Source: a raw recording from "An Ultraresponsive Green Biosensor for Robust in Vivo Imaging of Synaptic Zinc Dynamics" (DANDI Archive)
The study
The authors express hpGRISZ, a genetically encoded green fluorescent zinc sensor, in neurons of the mouse auditory cortex. Many cortical synapses release zinc together with glutamate, and the study asks whether the sensor can report sound-evoked synaptic zinc in vivo.

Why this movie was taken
It is one of several two-photon recordings, from different mice and fields, of trains of sounds of different loudness; not chosen for what it shows. Mouse GRISZ_02: female, SOM-cre, P66, AAV9.hsyn-hpGRISZ in right auditory cortex, no drug. Excitation 920 nm. Left: fluorescence (brighter with extracellular zinc). Right: dF/F against each pixel's median over time, smoothed, dim pixels damped; mid-grey none, white +8.3%, black -8.3%. 100 ms broadband sounds at about 6 s (30 dB), 13 s (80 dB), 20 s (70 dB), 27 s (60 dB), 34 s (50 dB) and 41 s (20 dB). Clip 0 to 49.52 s, 125 frames, about 0.4 s apart. Mean of 10 repeats, two raw frames averaged per frame, so single-trial and fast events are blurred. The authors motion-corrected the movies; bleaching is not corrected. Abrupt bright or dark patches or bands, also at loud sounds, can be tissue movement. No scale given; the picture may be rotated or mirrored.

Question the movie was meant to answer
Does hpGRISZ fluorescence change around the sounds, and if so where, when, and does it depend on loudness?

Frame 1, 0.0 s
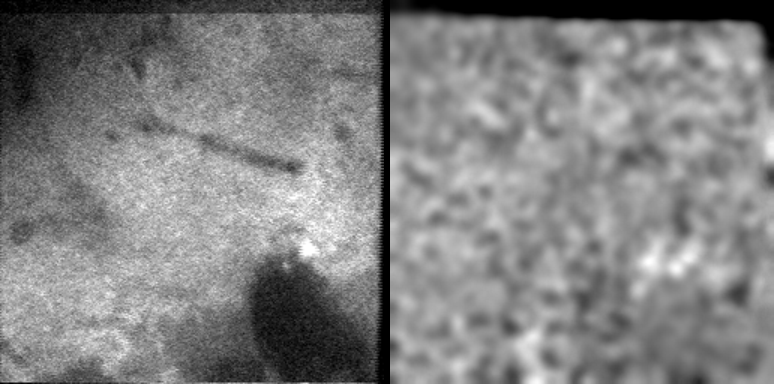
The neuropil of the mouse auditory cortex fills this field, a dense felt of axons, dendrites and synapses whose neurons carry hpGRISZ. The synapsin promoter drives the sensor in neurons generally, so the SOM-cre background should not restrict it to somatostatin cells. The diffuse glow comes from many overlapping membranes, and single synapses cannot be told apart. Blood vessels make no sensor and so appear as gaps: the thin dark line is probably a capillary, and the large dark oval a bigger vessel crossing the plane.

In cortex, the transporter ZnT3 loads zinc into vesicles of a subset of glutamatergic terminals. Firing releases it with glutamate, and it can then modulate nearby receptors, notably by inhibiting NMDA receptors, before it is cleared. The sounds should drive these terminals to different degrees, testing whether extracellular zinc rises with loudness.

No sound has played yet, so this is the resting state. The baseline glow reports sensor abundance as well as zinc. The dF/F map shows a fine mottle without regional structure, as expected from noise, but the neuropil as a whole sits about 1.5% above its median for the recording, as a sensor not yet bleached would. The brighter spots at the tip of the large vessel lie on a steep brightness edge, where slight movement or vessel pulsation could explain them better than local zinc release.

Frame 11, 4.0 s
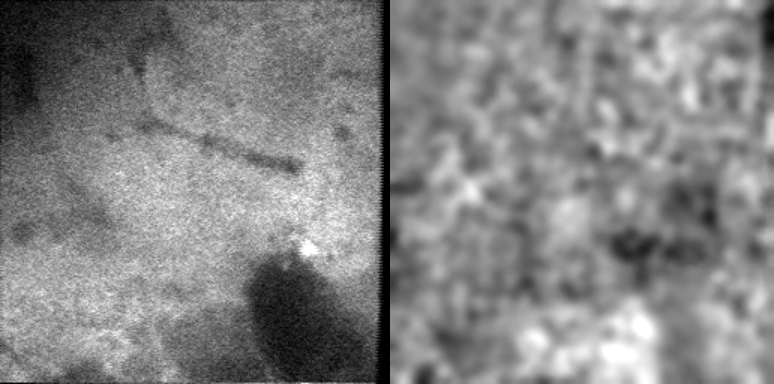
The cortex is still unstimulated, since the first sound comes at about 6 s, so nothing here can be a sound-evoked zinc response. The neuropil away from the large vessel dims by about 1% in the first 1.6 s and then levels off, which probably reflects early bleaching rather than falling zinc; dF/F otherwise holds a fine mottle with a weak bright rim at the large vessel's tip. By 4.0 s that rim has abruptly turned dark, while tissue beside the vessel's flank has brightened by about 7%.

Paired changes of opposite sign around a vessel fit brain movement better than zinc release: neuropil and dark lumen trade places at the edge. The capillary also looks fainter and less crisp, suggesting that the tissue shifted slightly in depth, which motion correction within the plane would not undo. The animal probably moved in one or more repeats; spontaneous synaptic zinc release cannot be excluded but would not readily explain the darkening. This supports the earlier movement reading, and it shows that large dF/F patches can arise here without any sound.

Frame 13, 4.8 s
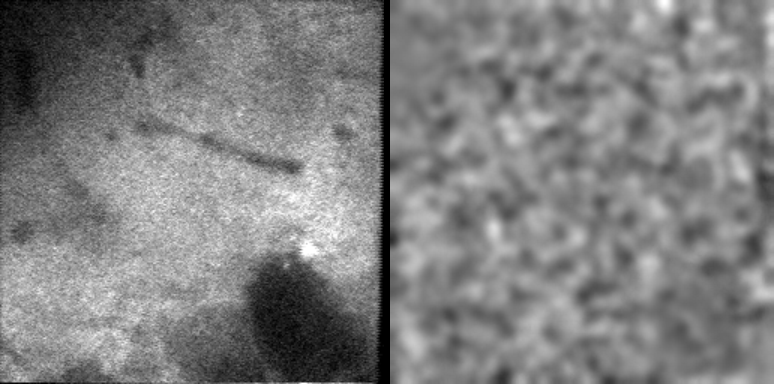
The cortex has settled back to its resting position before any sound has played. At 4.4 s the disturbance is fading but has also changed shape: darkening persists above the large vessel's tip, a thin bright rim now outlines the vessel, and a bright strip appears at the field's edge. By 4.8 s the bright and dark patches are both gone, leaving fine mottle. The capillary is crisp again and the neuropil beyond the vessel's tip has regained its brightness.

Anatomy and dF/F recovering together, within about 0.8 s, strengthens the movement reading: the same neuropil has probably returned to the focal plane. Zinc clearance might be as quick, but it would not sharpen a capillary or refill darkened tissue. With no lasting offset, the neuropil enters the first, quiet 30 dB sound near its resting level. A zinc response should then follow the sound and leave vessel outlines unchanged.

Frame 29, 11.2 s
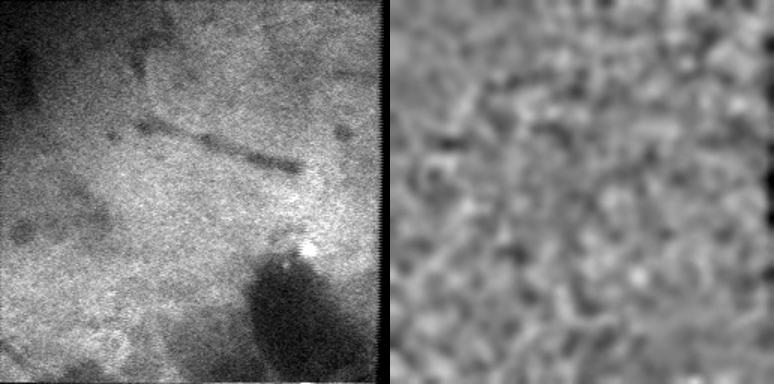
The auditory cortex shows no visible zinc response to the quiet 30 dB sound at about 6 s. Just before it, at 5.6 s, a thin bright rim outlines the large vessel's tip; a thin bright streak beside the vessel at 6.0 s is probably its remnant, and a small bright spot near the tip at 8.0 s is equally brief. All lie on the steep vessel border, where slight motion or pulsation could produce them, and the first of them precedes the sound. From 6.0 to 11.2 s the neuropil keeps its resting glow, dF/F remains a mottle that rearranges from frame to frame, and the capillary stays sharp, so a large shift in depth is unlikely to be hiding a response.

A soft 100 ms sound probably recruits few zinc-containing terminals here, and what they release may be diluted, bound or cleared before the sensor brightens measurably. Averaged over the neuropil away from the large vessel, fluorescence changes by less than 0.1% in the first second or so after the sound, within its ordinary wander of about 0.15%, so a shared rise of half a per cent can be set aside; smaller, briefer or synapse-sized release cannot. The stable neuropil leaves a clean baseline for the 80 dB sound at about 13 s, which should drive far more synapses.

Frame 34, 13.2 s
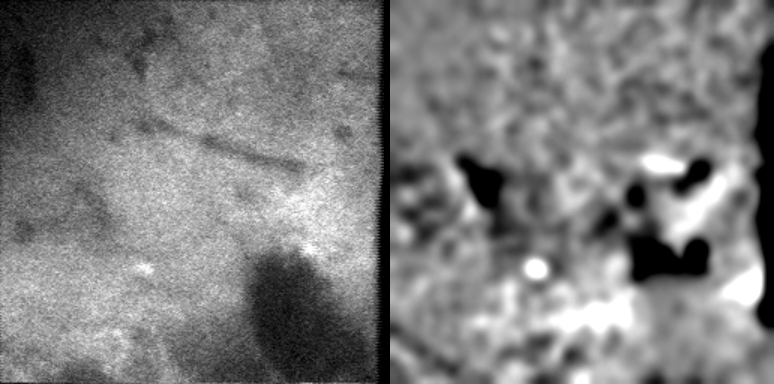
The loud 80 dB sound, at about 13 s, coincides with an abrupt shift of the cortex, so any early zinc signal is masked. Through 12.8 s the neuropil stays at rest. At 13.2 s the near end of the capillary pales, the bright spot at the large vessel's tip fades, and a compact structure nearly half again as bright as its surroundings appears in neuropil that was featureless before. The tissue at the vessel's tip darkens and its flank brightens, a pairing also seen at 4.0 s.

Structures vanishing and appearing together suggest that a slightly different depth has entered the focal plane; zinc release alone would not do this. All of this begins along one straight front, with tissue on the other side unchanged. The image is scanned line by line, so that front probably marks the moment the brain moved, not a boundary in the tissue. A startle-like twitch is a likely cause: in other mice 80 dB tones reliably trigger whisking with a whole-body twitch (PMC13326863), although the 4.0 s shift shows movement can also occur without sound. The 80 dB sound probably does drive zinc-containing terminals, but their contribution to the bright patches cannot be separated here. A brightening that outlasts the return of sharp anatomy would be better evidence.

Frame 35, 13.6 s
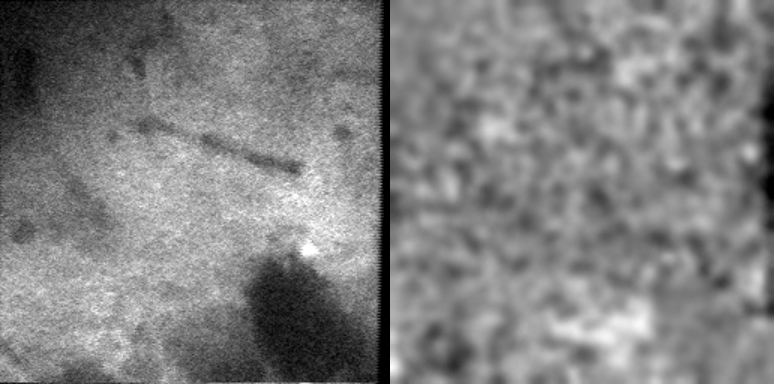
The cortex has largely returned to its resting position within about 0.4 s of the 80 dB shift. The capillary is crisp again, the bright spot is back at the large vessel's tip, and the compact structure in the neuropil has gone, so the original depth is probably back in focus. The strong dark patches have vanished with them, which supports movement as their cause, and so brief a disturbance fits a twitch.

One brightening outlasts this recovery: the neuropil along the large vessel's flank stays raised by about 3-5%, with less intense peaks than at 13.2 s and now without a dark partner at the tip. Zinc released by sound-driven terminals could contribute, but the patch sits exactly where movement brightened the tissue. A small residual displacement, perhaps in only some of the averaged repeats, is the simpler explanation, and the remaining dark strip at the field's edge hints at one. Elsewhere the neuropil shows only mottle. Persistence on this flank would not be enough to show zinc; a response should also appear in neuropil away from the vessel edge while the anatomy holds still.

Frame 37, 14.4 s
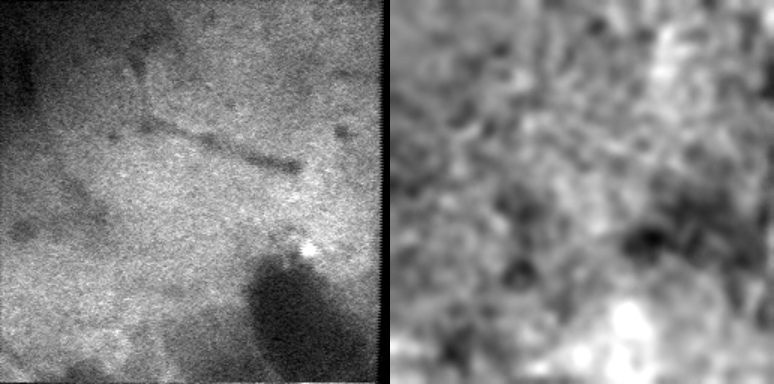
The cortex is displaced again, more than a second after the 80 dB sound, so it had not settled for good. The flank of the large vessel has in fact stayed about 5% bright since the sound; at 14.0 s its brightening is diffuse and small dark spots are forming near the vessel's tip. By 14.4 s the flank has reached about 8% while neuropil beyond the tip has darkened by nearly 4%, the same opposed pair seen at 4.0 and 13.2 s.

The anatomy changes too: the capillary becomes fainter and thinner, and a branch joining its far end is now clearer. This suggests that a slightly different depth is in focus, probably as the animal moves in some repeats after the loud sound. The change is smooth across the field, without the straight front of 13.2 s, as expected if the tissue moved more slowly or at different moments in different repeats.

Slow zinc accumulation would not darken neighbouring neuropil or reveal a vessel branch, although a smaller zinc rise could be hidden beneath. Brightening on this flank therefore cannot by itself indicate zinc.

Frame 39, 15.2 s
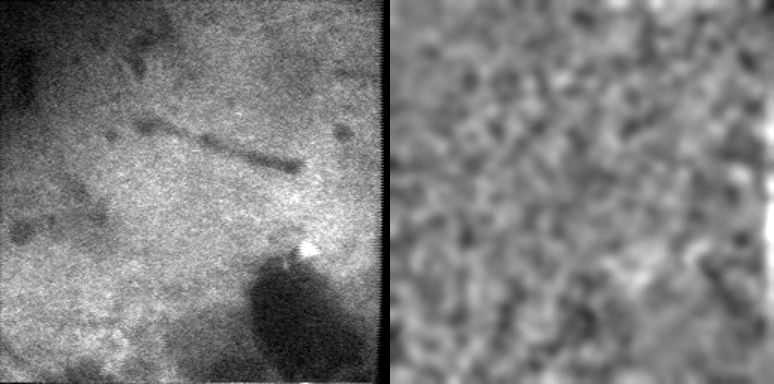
The cortex settles back toward its resting position, and about 2 s after the 80 dB sound the neuropil shows no lasting zinc rise. By 14.8 s the darkening beyond the large vessel's tip has mostly gone and the flank brightening is weak and patchy; by 15.2 s the flank is no longer raised. The capillary is thick and crisp again and the branch at its far end has faded, so the original depth is probably back in focus.

A small sideways offset probably remains: the strip at the field's edge flips from dark to bright, and the large vessel now carries a faint bright patch at its tip and a dark line along its opposite flank.

The flank signal faded as the anatomy recovered, which weakens the case for zinc contributing to it at 13.6 s. A brief zinc transient during the movement, or a small rise shared across the field, could still have been missed.

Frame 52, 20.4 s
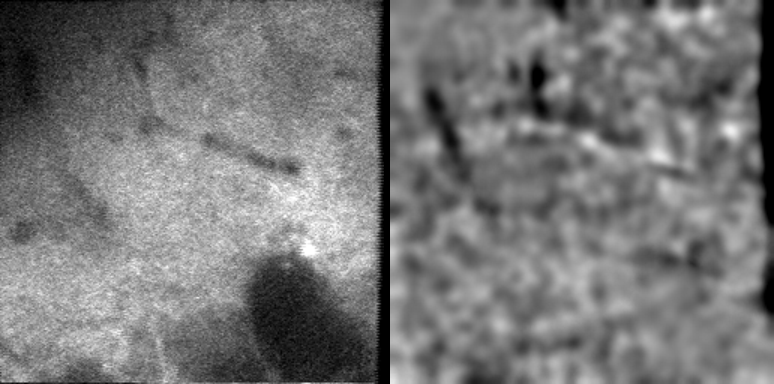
The auditory cortex shifts again with the 70 dB sound at about 20 s, and what changes is which vessels lie in focus, not a visible spread of zinc. By 20.4 s part of the capillary has faded into neuropil and brightened in dF/F, while the branch joining its far end has slipped sideways and become clearer. Another narrow dark streak on the far side of that branch is probably a further capillary entering the plane.

Such thin, vessel-shaped pairs fit a change in depth with some sideways slip. The opposed patches around the large vessel do not recur, perhaps because of timing: the disturbance is concentrated in the part of the field scanned first, so the tissue may have been back in place when the scan reached that vessel. A startle is plausible, though the strip at the field's edge had already darkened at 19.6 s, before the sound. The neuropil away from the large vessel also dims by about half a per cent from 20.0 s, the opposite of a zinc response.

From 16.0 to 19.6 s the neuropil showed only mottle, so no slow zinc rise is visible after the 80 dB sound. Early zinc release after 70 dB may be hidden by the movement.

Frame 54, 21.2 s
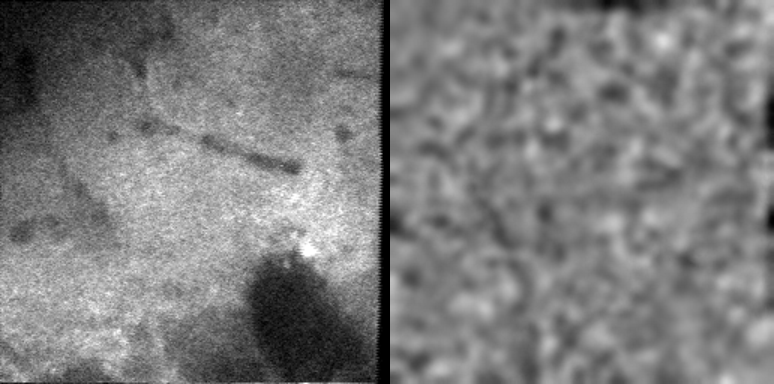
The cortex returns to its resting depth within about 0.4 s of the 70 dB shift, leaving no visible zinc rise behind. By 20.8 s the capillary is again a continuous dark line, the branch at its far end has faded back, and the thin bright and dark vessel traces have gone from dF/F together. Sensor in fixed neuropil would not redraw vessels this way, so the recovery supports movement as the cause at 20.4 s.

The tissue settles faster than after 80 dB, when shifts recurred for about 2 s. Perhaps the startle was weaker, but one presentation level each cannot establish that. The dark strip at the field's edge outlasts the depth change and is only breaking up at 21.2 s, so a small sideways offset probably lingers.

With the anatomy restored, the neuropil shows only shifting mottle. Any zinc released was therefore probably brief and hidden by the movement, or too small or diffuse to rise above this noise.

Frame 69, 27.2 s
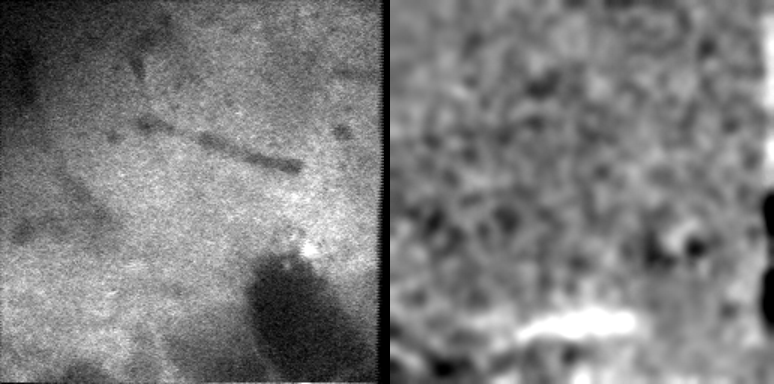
The cortex moves again with the 60 dB sound at about 27 s, so this third abrupt change still does not isolate synaptic zinc. At 27.2 s a bright band follows the border between bright neuropil and the dim tissue flanking the large vessel, as if brighter neuropil had slid into that dim zone. Dark spots flank a brighter one at the vessel's tip, and the textured neuropil farther along that side blurs and partly darkens.

The capillary stays crisp, but this does not mean it held still: most of the change starts at a straight front in the last fifth of the scan, after the capillary had been imaged. The brain therefore probably twitched late in the picture, much as at 13.2 s but caught at a different point. Zinc release could add to the band, but its sharp fit to a brightness border and the nearby darkening favour movement.

From 22.4 to 26.4 s the neuropil showed only mottle, a faint vessel outline and a flickering field edge, so no slow zinc rise is visible after 70 dB.

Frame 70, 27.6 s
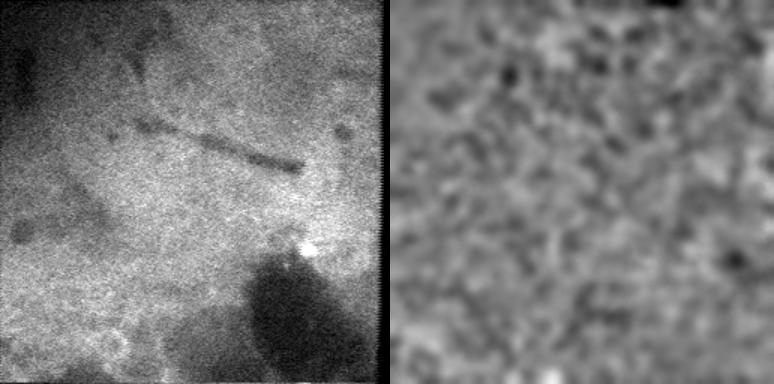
The cortex has returned to its resting position within about 0.4 s of the 60 dB shift, and the brightening has gone with the displacement. At 27.6 s the dim tissue beside the large vessel has its sharp border back where the bright band lay, and the spot at the vessel's tip is compact again. The blurred texture farther along resolves into small rings, perhaps cell bodies outlined by sensor on their surface.

Signal and anatomy recovering together supports displaced neuropil as the source of the band. Fast zinc clearance could end a signal this quickly, but would not redraw the border or the rings.

The neuropil now shows only mottle. One dark spot near the vessel's tip is too small and isolated to interpret, and a drop there would not be zinc release. As after 70 dB, any evoked zinc was probably brief and masked, or below the noise.

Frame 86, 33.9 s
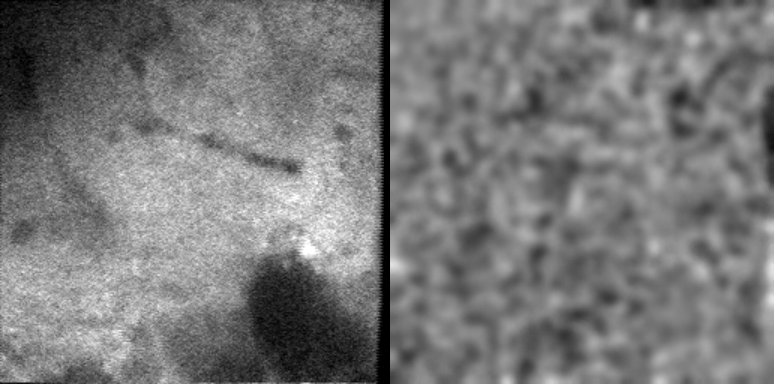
The auditory cortex shows no delayed zinc rise in the 6 s or so after the 60 dB sound. From 28.8 to 32.7 s the capillary stays crisp and the neuropil keeps its resting glow, with only mottle in dF/F. A dark patch on the border of the dim tissue at 29.6 s and a thin dark arc around the large vessel's tip at 32.7 s are both brief. Because they trace brightness borders, slight motion or vessel pulsation explains them better than a local change in zinc.

At 33.9 s, about when the 50 dB sound plays, the cortex is still essentially at rest. The far part of the capillary looks slightly paler, but its near part and the bright spot at the large vessel's tip are as sharp as before, and the strip at the field's edge shows both bright and dark stretches. Any shift is slight, without the strong patches seen with the louder sounds. No coherent brightening accompanies it, though this frame is too early to show much of a zinc response.

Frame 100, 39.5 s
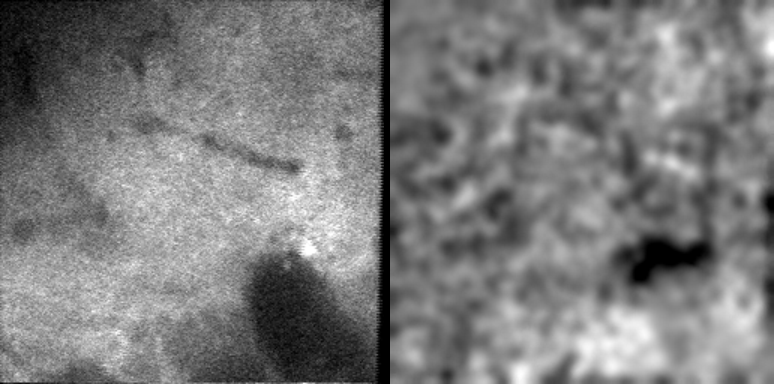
The auditory cortex is disturbed weakly just after the 50 dB sound, then shifts strongly from 39.1 s, nearly 2 s before the next sound. At 34.3 s the neuropil becomes coarsely streaked, two small dark spots appear at the large vessel's tip and the field-edge strip turns dark; by 34.7 s all but a remnant of the strip has gone. This looks like a smaller version of the shifts at the louder sounds, and in other mice tones of 50 dB can still trigger slight twitches (PMC13326863). The neuropil shows no net brightening, then or in the next 4 s, when mottle, a flickering field edge and thin dark traces at the vessel's rim remain.

At 39.1 s the dim tissue along that vessel's flank brightens by about 5%, and by 39.5 s the tissue at its tip has darkened strongly, much as at 4.0 s. The capillary pales, and its near end leaves a bright streak in dF/F, as if neuropil had moved into its place. Delayed zinc release would explain neither that nor the darkening, though it could add to the milder brightening beyond the capillary.

The animal probably moved spontaneously in some repeats, so the 20 dB sound may not meet a settled baseline.

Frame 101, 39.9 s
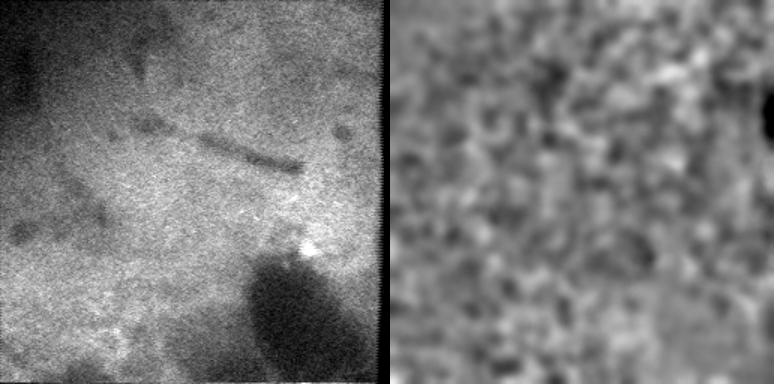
The cortex has largely returned to its resting position within about 0.4 s, roughly 1 s before the 20 dB sound. The strong darkening at the large vessel's tip has gone and the dim tissue along its flank is only faintly raised. The near half of the capillary has regained most of its contrast and its bright streak has disappeared, while its far half is still pale, so the original depth is not yet fully back in focus. Brightening and darkening ended together as the vessel's near half sharpened, which fits neuropil sliding back into place. Zinc clearance could end a brightening this fast, but would neither refill the dark patch nor sharpen a capillary.

The brightening beyond the capillary has shrunk to small patches close to the mottle, so it gives little support for a spontaneous zinc rise. A dark spot at the field's edge suggests a slight sideways offset remains. Unless the animal moves again, the 20 dB sound should meet neuropil close to rest.

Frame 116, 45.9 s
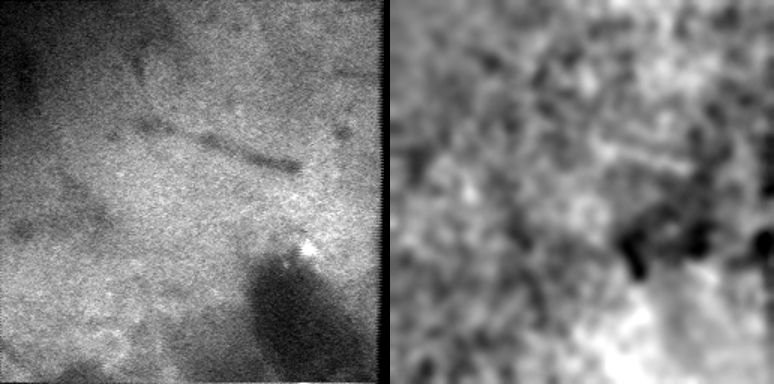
The auditory cortex shows no convincing zinc response to the 20 dB sound at about 41 s, then shifts from 45.5 s, more than 4 s later. As expected, the neuropil met this sound close to rest: the capillary is sharp at 40.7 s, and at 41.1 and 41.5 s only small dark spots mark the large vessel's tip. The neuropil away from that vessel gains about half a per cent by 41.9 s and loses it by 43.1 s, but the climb starts before the sound and swings of this size occur at other times too. Through 45.1 s dF/F otherwise holds mottle and a field-edge strip that turns from dark to bright, probably a small sideways drift. So soft a sound probably recruits few zinc-containing terminals.

At 45.5 s the dim flank of the large vessel brightens by about 5%; by 45.9 s it has reached nearly 8% and neuropil at the tip has darkened by nearly 5%, the opposed pair of 4.0 and 39.5 s. The capillary pales, leaving a bright line along its course, so a slightly different depth is probably in focus. Such a late, opposed change fits spontaneous movement better than delayed zinc release. Its recurrence far from sounds suggests that this tissue has a habitual way of shifting.

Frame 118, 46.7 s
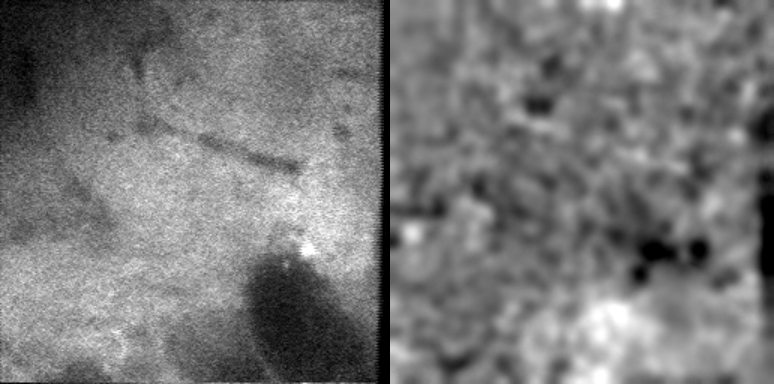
The cortex stays displaced for longer than after most earlier shifts, and 0.8 s on it has not settled. At 46.3 s the flank of the large vessel is almost as bright as before, at about 7%, while the broad darkening at its tip has contracted. By 46.7 s the flank has eased to about 5%, with compact dark spots hugging the tip. The bright line along the capillary has weakened to a trace in dF/F, but the vessel itself is still paler than at rest, so the original depth has not returned.

The flank alone might resemble zinc lingering outside the cells, but tip darkening and a pale capillary accompany it, so displaced neuropil is the better explanation. Averaging repeats in which the animal moved at slightly different times could also stretch the recovery. The dark strip at the field's edge has lengthened, so some sideways offset probably remains. Nearly 6 s after the 20 dB sound, the neuropil elsewhere shows only mottle, with no sign of a spreading zinc rise.

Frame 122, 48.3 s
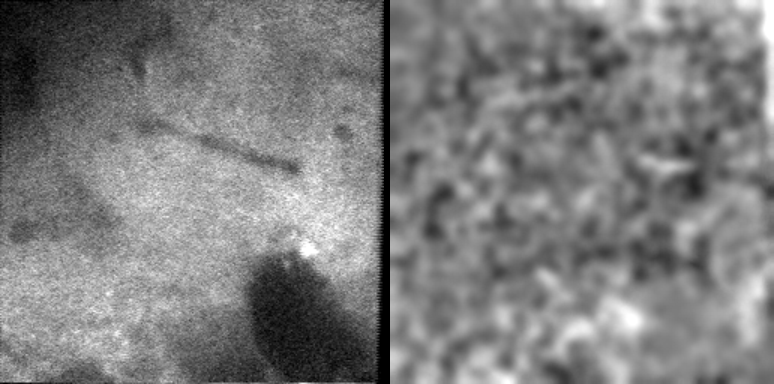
The cortex drifts back toward rest unevenly, with partial relapses, and is still slightly displaced at 48.3 s, nearly 3 s after the shift began, rather than recovering within the 0.4-0.8 s typical of earlier shifts. The large vessel's flank brightens again to about 7% at 47.1 s, eases to 4.5%, rises to 6% at 47.9 s and falls to 4% at 48.3 s, while the darkening at its tip thins to a faint band. The capillary is palest when the flank is brightest, at 47.1 and 47.9 s, and regains contrast at 47.5 s, so tissue position and signal vary together.

The flank's decline alone might pass for zinc clearance, but the relapses, the fading dark partner and the matching changes in the capillary favour tissue that keeps moving. At 48.3 s part of the field-edge strip has flipped to bright and the capillary's near end carries a bright streak beside a dark one, which suggests a small sideways slip.

More than 7 s after the last sound, the remaining neuropil shows only mottle. Across this field the clearest changes at 80, 70 and 60 dB came with movement, so they do not establish loudness-dependent zinc release. The averaged neuropil away from the large vessel showed no clear rise after any sound, although it could have hidden one well below half a per cent.

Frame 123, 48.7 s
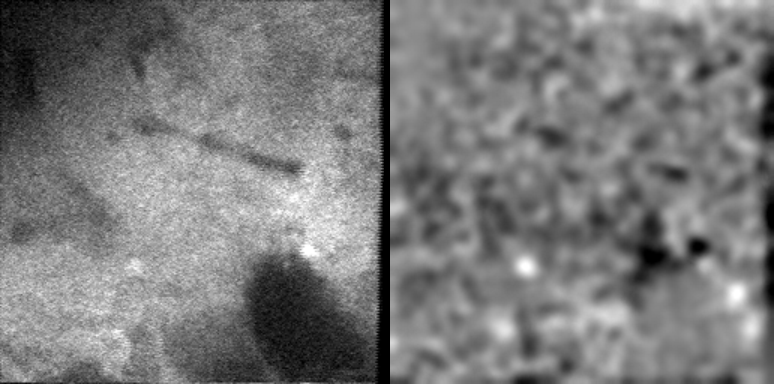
The cortex is still not settled: it slips again at 48.7 s, nearly 8 s after the last sound. At the capillary's near end the bright streak is replaced by a dark one, and the strip at the field's edge flips back from bright to dark, which suggests a small sideways reversal. Neuropil at the large vessel's tip darkens again in two compact spots, but its flank loses the brighter patches, so this is not the full opposed pair of 45.9 s.

A small bright structure also emerges in neuropil beyond the flank, visible in the fluorescence itself, perhaps the one seen at 13.2 s. Local zinc release could brighten such a spot, but its appearance alongside the vessel changes favours a bright structure moving into focus. The capillary stays crisp, so any depth change is probably slight or uneven. No broader zinc rise is visible.

